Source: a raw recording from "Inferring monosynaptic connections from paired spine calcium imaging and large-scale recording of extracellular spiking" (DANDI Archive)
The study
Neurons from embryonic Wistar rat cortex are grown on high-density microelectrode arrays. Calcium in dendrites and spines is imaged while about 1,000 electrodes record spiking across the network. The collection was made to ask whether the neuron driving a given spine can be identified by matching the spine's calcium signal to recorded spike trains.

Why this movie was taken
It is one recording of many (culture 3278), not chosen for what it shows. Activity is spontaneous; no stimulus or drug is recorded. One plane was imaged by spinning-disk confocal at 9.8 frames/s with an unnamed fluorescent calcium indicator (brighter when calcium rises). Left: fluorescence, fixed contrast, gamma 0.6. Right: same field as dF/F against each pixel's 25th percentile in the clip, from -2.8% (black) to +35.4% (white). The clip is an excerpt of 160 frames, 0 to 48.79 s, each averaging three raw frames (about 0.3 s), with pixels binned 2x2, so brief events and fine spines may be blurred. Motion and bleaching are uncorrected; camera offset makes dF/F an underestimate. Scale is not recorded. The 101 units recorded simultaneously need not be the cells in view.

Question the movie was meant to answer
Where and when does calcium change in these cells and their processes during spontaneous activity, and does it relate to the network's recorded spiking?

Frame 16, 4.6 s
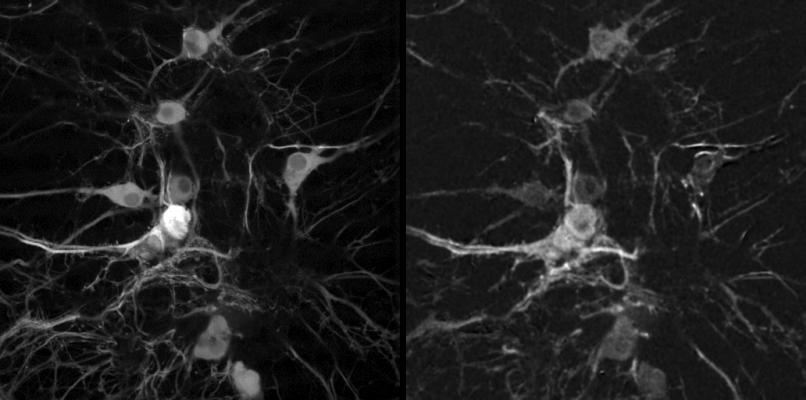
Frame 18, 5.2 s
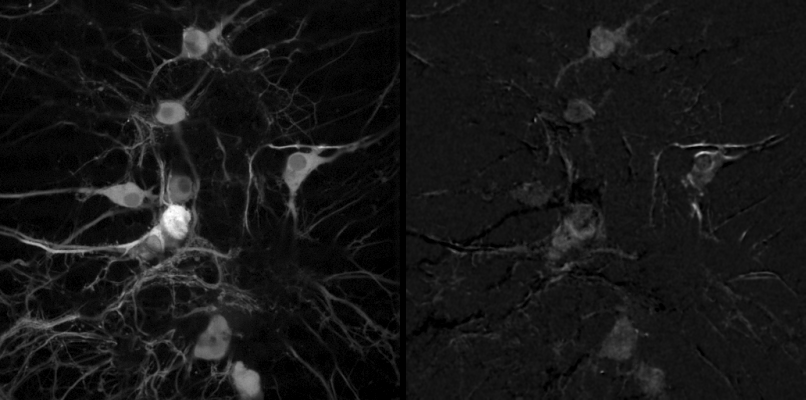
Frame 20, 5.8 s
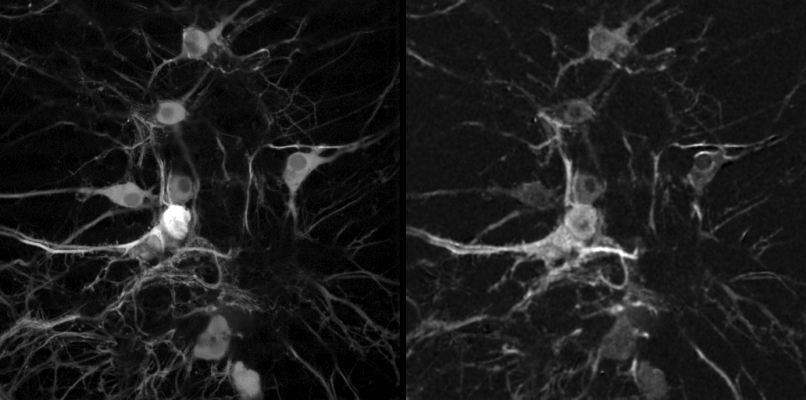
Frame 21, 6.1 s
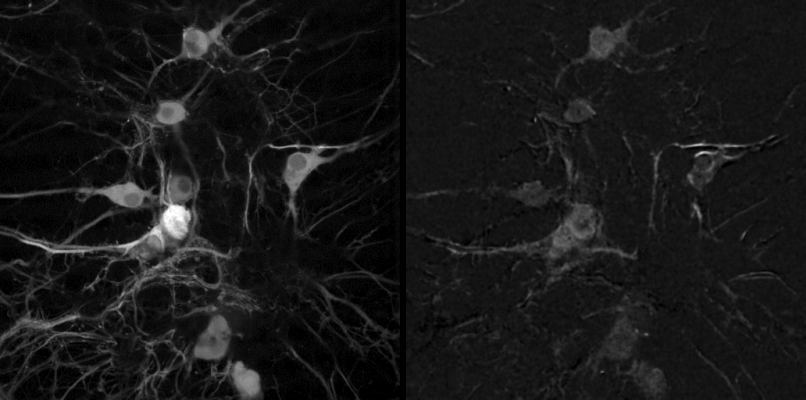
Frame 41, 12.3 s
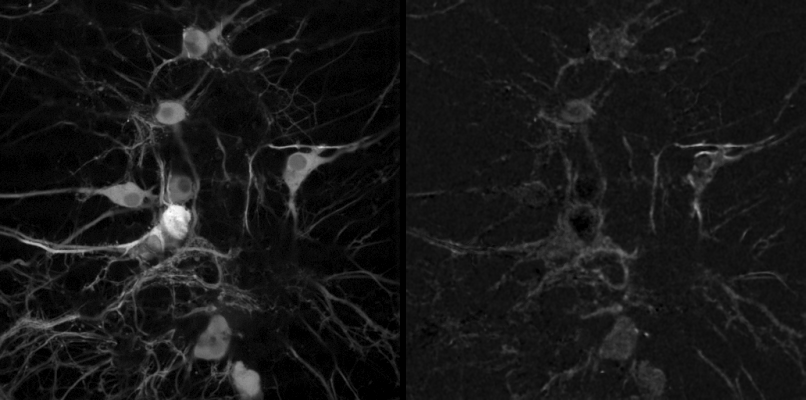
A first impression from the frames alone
Puncta light on a dendrite whose soma is nearly silent, and not in proportion to burst size. Frames show: small bright puncta on or beside this dendrite at 4.6 s and 33.4 s, and fainter ones at 27.6 s, while the parent soma changes little. They are not obvious at 5.8 s, although the cluster's elevation is at least as broad. At 27.6 and 33.4 s they are visible while the cluster is already fading. Established: NMDA-receptor entry can light single spines without somatic spiking. Inference: these may be synaptic inputs with their own presynaptic source, which is the event the study seeks, or boutons of a crossing axon. Edge stripes from drift on this neuron lower confidence.

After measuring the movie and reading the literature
Scattered calcium dots flash together, probably one axon
Small dots that light up around a quiet nerve cell are real, but ten of them, some about 140 pixels apart, share one pattern of flashes, so they are more likely swellings on one passing axon than separate inputs, although no marker was there to prove it.

What would settle this could not be done: there is no synaptic marker, and neither raw frames nor separate unit trains were available. A test of amplitude variability came out partly against the simplest reading.

The first reader saw bright spots on the descending dendrite of a nearly silent neuron and wondered whether they were inputs with their own presynaptic source. The spots are real. Local drift stays below 0.17 pixel and registration does not remove them. Four spots rise together at 10 of 10 events and hardly at nine other peaks, including 5.8, 18.4 and 37.1 s, when the bright cluster responds.

Their identity is suggested by where else that event list appears. An unguided search grouped 10 of 55 candidate puncta, five near this neuron and five about 80-140 pixels away. All five distant ones follow the near four (r 0.83-0.94; shifted controls at most 0.26), and nine puncta respond in 89 of 90 site-events. A faint thread joins near beads beside, not along, the dendrite, though its midpoint passes in only 7 of 10 events. Varicosities on one passing axon would give this. That is inference. Amplitudes vary between sites two to three times more than quiet noise at most sites, which boutons may do but spines fed by a shared axon would do too, so I put axon at 78% and spines at 17%. Separate, independent inputs are contradicted for these puncta.

The claim about burst size needs correcting. The spots match the calcium cluster poorly (rho 0.18), but follow electrical burst size (rho 0.52-0.60): they join 6 of 6 listed bursts above 200 spikes, 3-4 of 9 middle ones and 0-1 of 17 small ones. Yet 8-10 of 15 bursts are joined in two epochs and 1 of 17 outside them, so size and epoch cannot be separated in this 49 s excerpt. The 27.6 s sighting is the tail of a 27.3 s event.

A second family of five spots has another event list, with one contaminated member. Similar groups occur provisionally in 2 of 4 other movies. Frame averaging and binning cannot create matching distant spots, but can hide failures, conduction order and spine shape.

The record gives no results and no paper was found. Simultaneous calcium rises in boutons of one neuron are known (PMC6477507); only this spontaneous case is added. The use is a caution: a punctum beside a quiet dendrite here may not be its spine, and looking for distant twins helps to tell.

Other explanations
1. Spines (or other postsynaptic sites) fed by one axon through NMDA receptors: about 17%. For: quiet soma and shaft; independent amplitude variation above quiet noise. Against: 89 of 90 site-events without failure at nine sites (single-stimulus success 0.65 in slice spines, PMC3269225, a check, but multi-spike bursts could hide failures); thread and beads off the dendrite.
2. Thin dendrite of an unseen spiking neuron, or several axons recruited together: about 4%. For: gaps between near and distant puncta; network bursts synchronise many cells. Against: the family skips bursts that other structures follow, and another family has another list.
3. Drift, focus or display artefact: about 1%. Edge stripes on this neuron are real, but registration, displacement and distant agreement argue against it for the puncta.
4. Independent inputs with separate sources (the reader's lead inference): contradicted for these puncta by the shared event list.

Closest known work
Nearest, PMC6477507 (opened): cultured neurons with synGCaMP6f, 38 boutons of one neuron recorded in parallel with varying amplitudes. Same: many boutons of one axon rise together. Differs: evoked spikes, presynaptic indicator, known parent cell. Left as new here: only a spontaneous example, with an indicator that is not known to be presynaptic, beside summed network spiking.
PMC6664352 (opened; review): bouton calcium follows spikes reliably, with over tenfold variation across boutons of one neuron.
PMC3269225 (opened): spine calcium on presynaptic activation in slice, success 0.65; the contrasting spine case.
PMC13254171 (opened): NMDA-receptor synaptic transients in culture under TTX and zero magnesium; shows the spine rival exists.
PMC4673430 (not opened, abstract): some neurons predict network bursts in cortical cultures.

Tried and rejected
Drift: rejected. Perisomatic boutons round the bright cluster: ring subtraction gave r 0.07-0.34 at (197,234), (197,229), (146,268) and (149,153), but 0.90 at (135,276) and 0.75 at (161,265), left undecided. Puncta count and residual clustering in other movies mainly returned parts of active dendrites; by the a check test the main movie's family had only 3 members, so detection depends on the criterion. The a check search also returned in the main movie a group of 14 that looks dendritic and a group of 3, not pursued. Release-variability test did not separate bouton from spine and leans partly against a pure shared signal. Checks failed on code errors.
PROCESSING: projection is excluded because one plane was imaged. Averaging three frames and 2x2 binning cannot create distant matching puncta, but merges spikes, hides conduction order and spine shape, and could hide failures. The 49 s excerpt holds ten events in two epochs and one later event, so it could produce the burst-size relation by chance of epoch.

